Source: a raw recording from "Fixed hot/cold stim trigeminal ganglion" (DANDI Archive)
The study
The authors image larval zebrafish by two-photon microscopy while flowing water is warmed and cooled in a fixed sequence, to ask how neurons respond to hot and cold. The target is the trigeminal ganglion, which holds the somatosensory neurons of the head; the description also names the lateral hypothalamus.

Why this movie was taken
It is one of several planes (index 1) from fish 98, 6 days old, nac -/-; Elavl3-H2B:GCaMP6s, each with its own run. The nuclear calcium indicator brightens as calcium rises with activity. Single grey panel, about 167 µm wide (0.434 µm pixels), unlabelled; neighbouring brain and ganglia may be in view. Clip 0-1073 s, 198 frames, each averaging 5.4 s, so brief events are blurred. Contrast is fixed; motion and bleaching are uncorrected, and sideways or depth shifts can mimic activity. Water temperature: 24 °C at start, 19 at 78 s, 25 at 107-116 s, 29 at 175 s, 28 at 196 s, 32 at 227 s, 30-31 until 323 s, cooling to 18 by 416 s, held to 497 s, 24-25 at 543-623 s, 30-31 at 662-751 s, 25-24 at 809-868 s, 18 at 924-971 s, 28 at 1008-1021 s, 25 at 1053 s, 31 at the end.

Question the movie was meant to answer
Does fluorescence of any nuclei change with water temperature, and if so which, when and in what direction?

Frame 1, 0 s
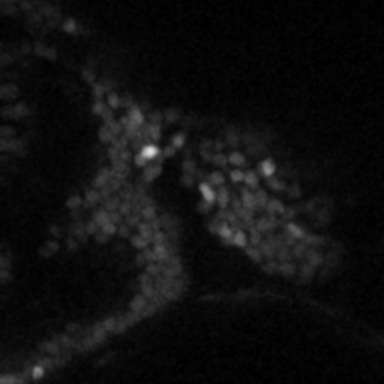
The trigeminal ganglion is probably the compact oval cluster of nuclei lying outside the brain, across a dark, nucleus-free gap from the densely packed neurons of the brain's lateral edge. The dark rounded structure bordered by a faint arc nearby may be the eye, but nothing here labels it. Trigeminal neurons send one branch into the skin of the head, where free endings sense touch, chemicals and temperature, and another into the hindbrain. In other work, zebrafish TRPV1a opens near 28 °C in vitro and its knockdown alters thermal preference, whereas losing TRPA1b does not change thermal escape [PMC10581778]; cold sensing in fish is less well understood. The resulting firing lets calcium into the cell, and the calcium reaches the nucleus, where H2B-GCaMP6s reports it slowly, over seconds. Warming and cooling the water therefore tests which neurons follow heat, cold or the change itself.

At 24 °C most nuclei in both tissues are dim, consistent with low resting calcium. A few stand out: several in the ganglion, including an elongated one at its brain-facing edge and one near its outer edge, and a very bright one close to the brain margin. These could be tonically active neurons, but high indicator expression or unhealthy cells would look the same, so only changes over time can tell.

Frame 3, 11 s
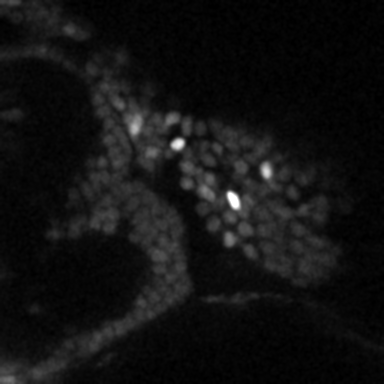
The fish's head is moving through the focal plane, so over these 11 s most of the change comes from which neurons are in view rather than from their firing. Nuclei are replaced throughout the brain and ganglion at once: dim cells sharpen along the ganglion's outer side, a curved band of brain tissue emerges, and the bright nucleus near the brain margin fades over two frames. The tissue is probably settling in its mount or shifting with the water flow.

The brightest ganglion nucleus now is not the elongated one noted before, which is still beside it and dimmer. It appears at 5 s and is much brighter by 11 s, as is another in the gap near the brain. Calcium could be rising in both, but entry into focus explains it equally well, so neither counts as a temperature response.

A thin dark cleft now separates the brain from the group holding the fading nucleus, so that cell probably lies outside the brain, in or beside the ganglion.

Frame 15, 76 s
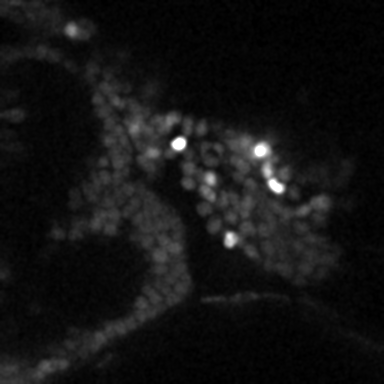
Single ganglion neurons are now firing at different times, and some become steadily more active as the water cools toward 19 °C. Their dim neighbours mostly hold position, so calcium explains these changes better than the earlier movement, though slight focal drift remains at the outer side. The neuron that was brightest at 11 s fades over about 20 s, which now favours a real calcium transient decaying over motion. A central neuron fires repeated bursts from 22 to 44 s, and one beside the cleft only around 44 s. Such staggered bursts are probably spontaneous.

Three cells are better candidates for cold responses: a neuron in the gap climbs from about 33 s to the display ceiling, a curved nucleus near the outer edge brightens from 27 s and stays bright, and one on the brain-facing edge rises until 60-65 s, then dims slightly. An outer-edge cell joins abruptly by 71-76 s. Most of the brain shows no matching change, but a nucleus at the far brain margin brightens by 76 s; the plane is drifting by then, so focus may contribute. With only one cooling, coincidence remains possible; rewarming should quiet true cold-responsive neurons.

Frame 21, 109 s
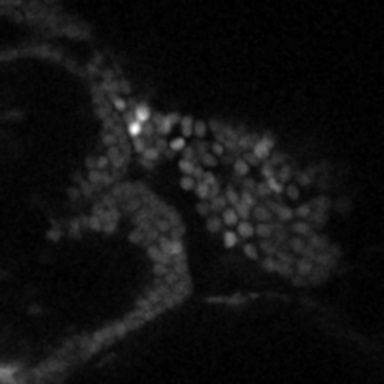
Several ganglion neurons that became active in the cold are quieting as the water rewarms from 19 to 25 °C, as expected if cold drives them. The curved nucleus starts to fade by about 87-93 s, followed by the gap neuron from 98 s, and both are near their neighbours' level by 109 s. The late-joining outer-edge cell also declines, while the brain-facing one falls less. Slow decay of nuclear calcium could explain some of the lag. The tissue shifts in depth as the water warms, but by 103-109 s the plane is again close to that of 15-50 s, when the gap neuron was much brighter, so its fall is mainly calcium. The bright nucleus at the far brain margin disappears too, where focus is harder to exclude.

Two neurons beside the cleft do the opposite, rising from about 93-98 s to become the brightest cells by 109 s. They may respond to warming or to cold ending, though entry into focus is possible. A cell beside the gap neuron flashes at 98 s alone, probably a spontaneous burst. One cycle cannot settle this; the cooling to 18 °C will test it.

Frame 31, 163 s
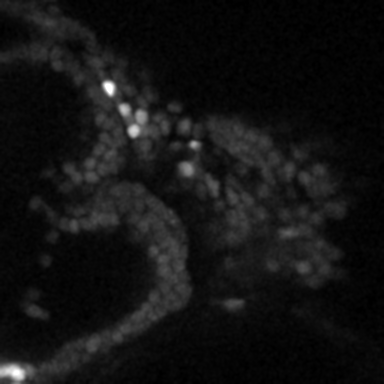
Individual ganglion neurons are firing as the water warms from 25 toward 29 °C, but not yet as a common heat response. The central neuron inside the brain-facing edge flashes at 120 s, falls by a third by 125 s and is quiet by 131-136 s, another of its short bursts followed by slow nuclear calcium decay. Between 136 and 147 s, a gap-bordering neuron and a smaller cell beside it brighten strongly while their neighbours hold still, so calcium is the likelier cause, and warming may drive them. The larger one is not the gap neuron that was active in the cold; that cell lies closer to the brain's cleft and stays dim throughout, so heat and cold here recruit different neighbours.

The two cleft neurons now diverge: one fades by 147 s while the other dips, then peaks at 153 s, so sustained warming alone does not explain both.

A cell lining the cleft near the brain margin becomes intense at 158 s, before most nuclei change, so it probably fires a burst. By 163 s the head has moved in depth, replacing nuclei throughout the ganglion and brain, and the ganglion's general dimming cannot be read as activity.

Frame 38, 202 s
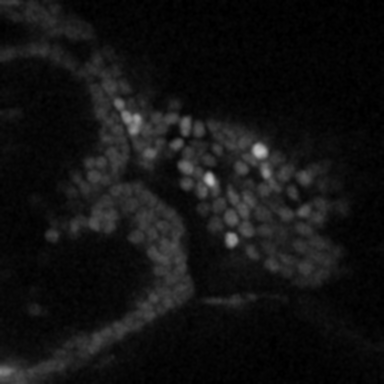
Different ganglion neurons fire in turn while the water holds at 28-29 °C, and one neuron lining the cleft shows the first sustained warm response. It climbs steadily from 163 to 196 s, more than doubling in brightness, while the brain's nuclei hold nearly the same plane, so calcium is the likely cause. Most of the ganglion does not join it. The bright cleft-lining cell near the brain margin fades smoothly over about 20 s, which fits decay after a burst.

The gap-bordering neuron and its small companion, which had peaked at 147-153 s during warming, rebrighten to a second, lower peak near 174 s as the ganglion sharpens again. The companion is dim by 191 s, and the larger cell sinks toward its neighbours' level by 202 s. They may respond to warming and then adapt, but spontaneous bursts with slow nuclear calcium decay would look similar, and returning focus exaggerates the second peak.

Meanwhile an outer-side neuron climbs from 185 s to a peak at 196 s, the central bursting neuron rises from 191 s, and a third at the brain-facing edge rises from 196 s. One brain nucleus flashes at 185-191 s. Their staggered onsets fit spontaneous firing or delayed warm responses; the coming rise to 32 °C should help.

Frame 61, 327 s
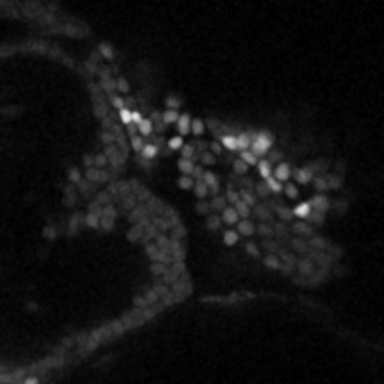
Rising heat probably drives a small group of trigeminal neurons hardest as the water nears 32 °C, while two adjacent neurons lining the cleft respond to warmth for much longer. By 223 s the central neuron and an elongated neighbour are intensely active, and the gap-bordering cell has rebrightened. The first two are quiet by 245 s in a similar plane, although the warmth persists; the elongated cell may be driven by heating or adapt, but the central one has burst repeatedly at other temperatures. The gap-bordering neuron stays intense through 272 s and is dim by 288 s, and its second rise during warming strengthens its case as heat-sensitive.

The first cleft-lining cell stays bright from about 207 s, and its neighbour joins it by about 272 s; both remain bright to 327 s, fitting sustained warmth signalling. An outer-side neuron peaks at 256 s and an elongated central one bursts at 272 s, probably independently. Two gap neurons build slowly, and a far-outer one climbs from about 283 s. Between 288 and 327 s, a cluster of outer-edge neurons brightens. Cooling has barely begun, and depth shifts persist, so this is not yet a cold response. Most brain nuclei stay unchanged, but one rises at 223 s and flickers until about 285 s.

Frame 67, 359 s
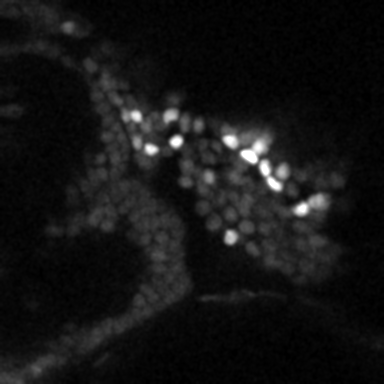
Cooling is now probably driving a distinct set of trigeminal neurons: as the water falls from about 30 °C, a row of cells along the ganglion's outer side becomes intensely active. One elongated neuron jumps between 332 and 338 s and then stays very bright, while two farther along the row climb more gradually through 359 s; one of these sits where the curved neuron fired in the first cooling, so its response probably repeats. Most inner ganglion neurons stay dim, so this is selective. The water is still near 26-27 °C, which suggests that these cells sense falling temperature rather than absolute cold.

The gap neuron active in the first cooling also climbs to the display ceiling, and other gap cells and the brain-facing one strengthen, though some were already active in steady warmth. The first of the two warm-responsive cells lining the cleft starts to fade from 349 s, and another cleft cell weakens. A neighbour of the outer row peaks near 349 s. A cleft-lining cell near the brain margin flashes from 338 to 349 s, but most brain nuclei do not follow. Depth drift grows toward 359 s, yet cannot easily explain several fixed nuclei brightening beside dim neighbours. Holding at 18 °C will test whether the response adapts.

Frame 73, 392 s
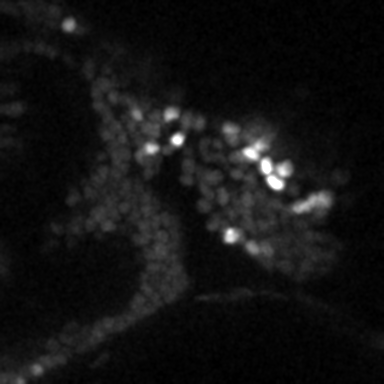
Cooling neurons are now diverging: two adjacent cells in the middle of the outer row stay intensely active while others weaken at different times, although the water is still cooling. The row's end nearest the gap fades first, one neuron declining steadily after 370 s. Its elongated neighbour drops sharply by 376 s, then returns to the display ceiling by 387-392 s. Adaptation or tuning to a narrower temperature range could explain the steady decline; the rebound suggests renewed bursting, or a depth shift, since nearby dim nuclei also change. The two steady cells are at the display ceiling, so adaptation or further rises there would be hidden.

The two cleft-lining neurons that stayed bright in warmth quiet together, one near baseline by 392 s, as expected if warmth drives them, although the changing plane may add to the loss. The brain-facing neuron stays strongly active and its neighbour rises modestly by 392 s. Two gap neurons remain bright, one dimming at the end. The central neuron briefly peaks at 365 s, probably spontaneously. A cell at the far brain margin brightens gradually, as it did in the first cooling, but most brain nuclei remain quiet, so the response is still concentrated in the ganglion.

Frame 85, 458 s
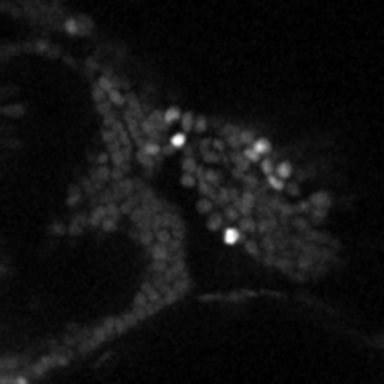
Most of the cooling-activated outer-row neurons are losing their response as the water reaches and holds 18 °C, which supports sensitivity to falling temperature, or adaptation, over steady cold sensing. The elongated far-outer group and the row's gap-side member already dim by 403 s, before the hold. The two intensely active middle cells leave the display ceiling one after the other, by about 425 and 447 s, and are modest by 458 s. A gradual fall over tens of seconds fits waning firing plus slow nuclear calcium decay, although a depth shift after 436 s may exaggerate the final drop.

Two neurons behave differently. The gap neuron that was also intense in the first cooling stays near the display ceiling, so a second cold episode sustains it, although it had begun to build in steady warmth. The brain-facing neuron dips until 425 s, then strengthens through 458 s, possibly signalling sustained cold, though a focal contribution is possible. The central neuron peaks at 414 s and decays by 436 s, and a cleft-lining cell near the brain margin flashes near 447 s, both probably spontaneously. A nucleus at the far brain margin and one in the thin brain band beside the possible eye stay bright, so a few brain cells may also follow cold.

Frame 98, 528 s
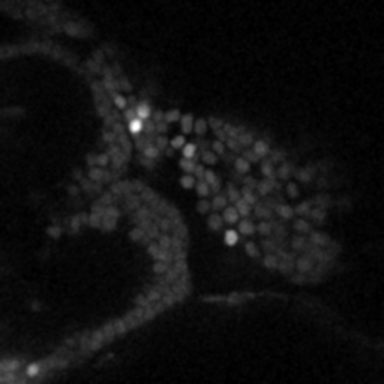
Two trigeminal neurons, one in the gap and one on the ganglion's brain-facing edge, probably signal sustained cold. Both stay at or near the display ceiling through the hold at 18 °C and at 507 s, then dim together at 517 and 528 s as the water rewarms. Both were candidates in the first cooling, and the gap cell now repeats that episode closely, intense in the cold and quiet on rewarming. Depth drift replaces many nuclei by 528 s, exaggerating the last drop, but both had already fallen at 517 s.

The outer-row cells instead kept losing activity during the hold: most are near baseline by 479 s, and one outer cell fades slowly through 528 s. This fits adaptation, or sensitivity to falling temperature.

During rewarming, two neurons beside the cleft brighten from 517 s and are strong by 528 s. They lie where two cleft neurons rose in the first rewarming, so warming or cold's end probably drives them, although depth is shifting again. Single flashes in another cleft cell (468 s) and the central neuron (490 s) are probably spontaneous.

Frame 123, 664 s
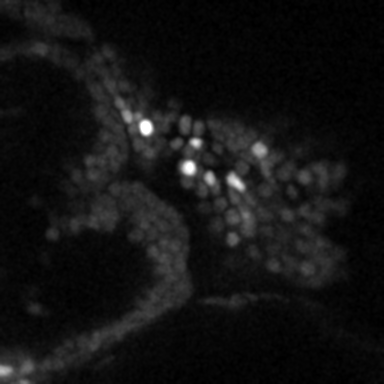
A group of trigeminal neurons is probably being driven by the second heating. At 643 s most gap neurons are dim, but by 664 s, with the water near 30 °C, a gap-bordering neuron, a smaller gap cell and an elongated inner neuron are all intensely active. Neighbouring nuclei mostly keep their places while these cells brighten, so calcium rise fits better than defocus. The gap-bordering and elongated cells lie where cells were recruited by the first heating. The elongated cell's neighbour, the central bursting neuron, brightens by 643 s, then dims and recovers; both also fired around 572 s at steady 24-25 °C, so they are not purely heat-driven. One of the warm-responsive cells lining the cleft starts to rise again by 664 s.

The two cleft neurons active during rewarming peak by 545 s and fall to about half by 566 s, partly transiently, but one rebounds near 599 and 643 s. A different cleft cell is intense at 664 s. An outer-side neuron peaks near 599-604 s, decays, then rebrightens with heating. Most brain nuclei stay quiet.

The brain-facing neuron brightens again at 599-621 s without cooling, so sustained cold alone does not explain it, although depth shifts contribute to its swings.

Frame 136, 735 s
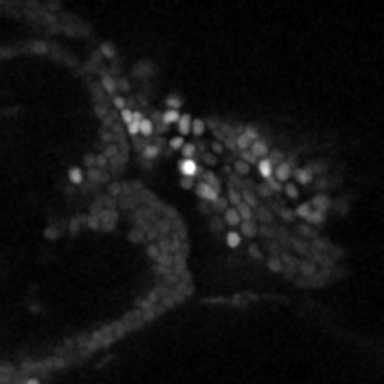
Steady warmth at 30-31 °C keeps one trigeminal neuron bursting while others recruited by the heating fall quiet. The gap-bordering neuron dips at 675 s, recovers by 692 s, falls close to its neighbours at 708 s, and fires strongly again at 714-724 and 735 s, so warmth probably maintains repeated bursts rather than steady firing. The elongated inner neuron dims at 686 s, rebounds at 697 s and is near baseline by 724 s, and the central neuron beside it peaks at 675 s and drops by 686 s. The small gap cell peaks around 681-686 s and is dim by 697 s. Adaptation would fit these declines, but the ganglion sharpens between 675 and 686 s, so a depth shift may contribute. The two cleft-lining neurons that were bright in the first warmth instead build gradually to 735 s, again fitting a sustained warm response.

Other neurons fire in turn: two outer cells near 697-703 s, a deeper elongated cell at 714 s, and an outer-row neuron at 703-708 and again at 735 s, probably spontaneously. The intense cleft cell dims, flares at 697 s and settles lower. One brain nucleus brightens at 686 s and again from 724 s, having also been active in the first warmth, but most of the brain stays quiet.

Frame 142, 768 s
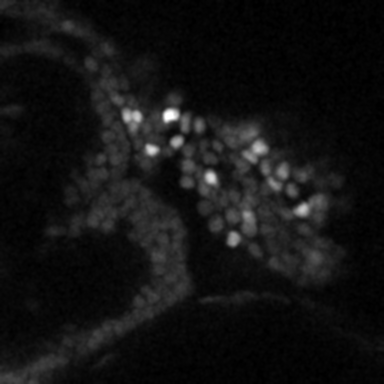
Warmth no longer holds the gap-bordering neuron active. It starts to weaken by 741 s, is clearly dimmer by 746 s and is near its neighbours' level by 757 s. The drop begins while the water is still above 30 °C, so the idea that warmth itself maintains its firing is weakened; adaptation or the end of a run of bursts fits as well. The two cleft-lining neurons do not share this drop: one peaks near 746 s and both are still bright as cooling starts, one of them strongly through 768 s.

As the water begins to cool from about 751 s, an outer-row neuron and its smaller neighbour brighten gradually, a far-outer one strengthens from 757 s, and a gap cell near the cleft climbs through 768 s. They are probably starting the outer row's cooling response again, though the changes are still modest. Another gap neuron rises before cooling, dips, then rises again by 763 s, so temperature alone does not explain it.

The central neuron fires abruptly at 757 s and is decaying by 768 s; it has burst at every temperature so far, so this is probably spontaneous. Two outer neurons and a cleft-lining cell near the brain margin flicker earlier, probably spontaneously too. Brain nuclei shift late, so some drift in depth continues.

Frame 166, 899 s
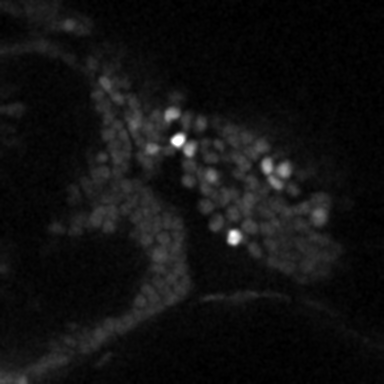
The trigeminal ganglion repeats its cooling response, and two kinds of cold sensitivity now separate more clearly. As water falls from about 30 to 24 °C, the outer row becomes strongly active: the far-outer neuron and an elongated one are bright by 790-812 s, and a neighbour peaks at 828-833 s. Most then weaken during the hold at 24-25 °C. Being recruited well above 18 °C supports these cells sensing falling temperature, then adapting, although one row member stays fairly bright through 899 s. Another, the elongated cell that jumped in the earlier cooling, is bright at 773-812 s, falls, then fires intensely at 850-861 s during the hold, probably a spontaneous burst. Meanwhile the two cleft-lining neurons that were bright in warmth fade, as expected if warmth drives them.

With renewed cooling, the brain-facing neuron and a gap neuron are among the brightest at 877-899 s, as expected if they encode colder temperatures; they are probably the earlier sustained-cold pair. The outer row barely re-engages so far. Both neurons dipped together around 850-855 s after brightening at 833 s, so a depth shift contributes. The brightest gap neuron at 768 s quiets by 812 s, and most brain nuclei remain dim.

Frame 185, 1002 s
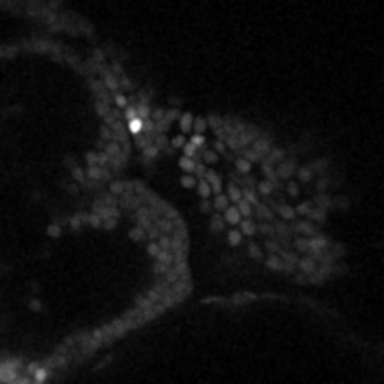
The second cold hold again separates two kinds of cold-sensitive trigeminal neuron. The gap neuron stays near the display ceiling as the water reaches and holds 18 °C, its third cold episode; the brain-facing neuron is also strong but less steady. Both quiet with rewarming, weaker by 986 s and near their neighbours' level by 1002 s. Many nuclei change by then as the tissue shifts in depth, but dim nuclei remain at both sites, so falling calcium probably contributes. The repeat strengthens sustained cold signalling, most clearly for the gap cell. The brain-facing cell's dip at 948 s comes at an extreme of the depth drift, so focus may explain it.

Part of the outer row does re-engage: adjacent cells strengthen by 915 s, then fade during the hold, as expected if they adapt or sense falling temperature.

As warming begins, a cleft neuron brightens at 986 s and is intense by 1002 s. A neuron at this place has risen in all three rewarmings from cold, favouring a response to warming or cold's end. Two brain nuclei may follow cold as well: one at the far brain margin is brighter from 915 s and gone by 1002 s, and one in the thin brain band beside the possible eye is intense near 920-937 s and fades during the hold.

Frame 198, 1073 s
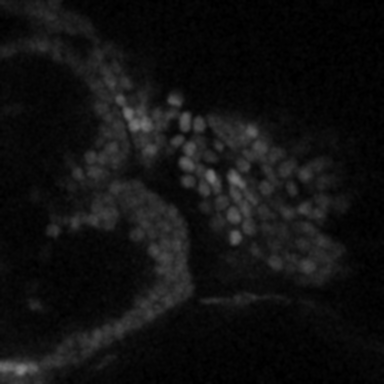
Trigeminal neurons answer even a small temperature reversal. As the water slips from 28 to 25 °C, three outer-row cells are bright by 1051 s and fade through 1073 s, again fitting sensitivity to falling temperature. The far-outer neuron, which also fired in both earlier coolings from warmth, is intense at 1035-1046 s, though it had fired in steady warmth too. The brain-facing neuron strengthens from 1035 s, is very bright at 1051-1062 s and drops by 1073 s as heating resumes; a gap cell follows a weaker version of this course, and the depth drift moves in step with both. This gap cell is not the sustained-cold one, which stays dim throughout, so the shallow reversal does not engage the most reliable cold neuron.

With the final rise toward 31 °C, the central neuron and the elongated heat-recruited one brighten, and a warm-responsive cell lining the cleft begins to rise, but the gap-bordering cell stays modest in the few seconds recorded. The intense cleft neuron is waning by 1035 s and its neighbour after 1046 s, so cleft activity is again transient.

A cell at the gap's outer edge peaks near 1024-1035 s, with unclear tuning. The tissue leaves focus around 1013-1019 s, but nearby nuclei are steadier from 1051 s. Most brain nuclei stay quiet.

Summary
Trigeminal neurons turn skin temperature into firing, which raises the nuclear calcium reported by H2B-GCaMP6s. Here separate small groups of neurons appear to carry different parts of the thermal signal, while most neighbours and brain nuclei stay dim. A gap neuron was intensely active in all three cold episodes (44-98, to 512 and 893-975 s) and quieted on each rewarming; a brain-facing neuron did so less reliably. Cooling from warmth drove a row along the ganglion's outer side from 332 s, most of which faded before or during the hold at 18 °C; it fired again at 790-833 s, and partly at 915 and 1051 s, and one member also in the first cooling. Two neurons lining the cleft stayed active in warmth (most of 207-350 and 664-800 s) and fell quiet in cold. Heating recruited gap-bordering and inner neurons near 32 °C (about 223 s) and again by 664 s, mostly in bursts. Other cleft neurons rose on rewarming (93-109, 517-528 and 986-1002 s). Staggered bursts unrelated to temperature, probably spontaneous, continued throughout, especially in one central neuron.

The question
Largely answered for a few cells: yes, some nuclei change with temperature. The main caution is that focal depth itself follows temperature, so cells must be compared at similar depth. The 0 and 392 s frames show a similar plane, yet the outer row and gap neuron are intense only at 392 s, so calcium is the likely cause. The gap neuron brightens in cold but also builds slowly in lasting warmth. The brain-facing cell also rose without cooling at 599-621 s, and its swings partly follow depth. At matched depth, one cleft-lining neuron is two to three times brighter in display near 30 °C than at 24-25 °C, and a recording one plane away shows the same pair following warmth. The gap-bordering neuron is very bright at 735 s but modest at 1073 s in a similar plane, though the last heating had only just arrived. In the brain, most nuclei do not respond; one nucleus brightened in each cold episode and another in both long warm periods, so a sparse brain response is possible.

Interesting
1. Cooling-activated neurons cluster along the ganglion's outer side. They could share a birth time, a subtype or a patch of skin. Clustering is fairly sure in this plane, but its cause is a guess. Volumetric imaging with motion correction, repeated across fish and with subtype markers or traced skin endings, would test it.

2. Neurons beside the cleft divide the warm signal: two follow lasting warmth, while others fire transiently after cold ends. The transient ones could sense warming or rebound from cold suppression, and all may belong to a neighbouring ganglion. Confidence is fair for the timing and low for identity, because focus shifted at every rewarming. Warming from 24 °C without prior cold, plus a ganglion marker, would separate these.

3. Heat-recruited neurons vary: the gap-bordering cell fires repeated bursts in warmth until about 741 s but barely responds at 28 °C near the end, and the elongated inner cell also fires at steady 24-25 °C. This could mean adaptation, sensitization or bursting that is only biased by heat. Confidence is low. Many identical, randomly timed heat pulses, with and without TRPV1 loss, would test it, since zebrafish TRPV1a opens near 28 °C in vitro [PMC10581778].

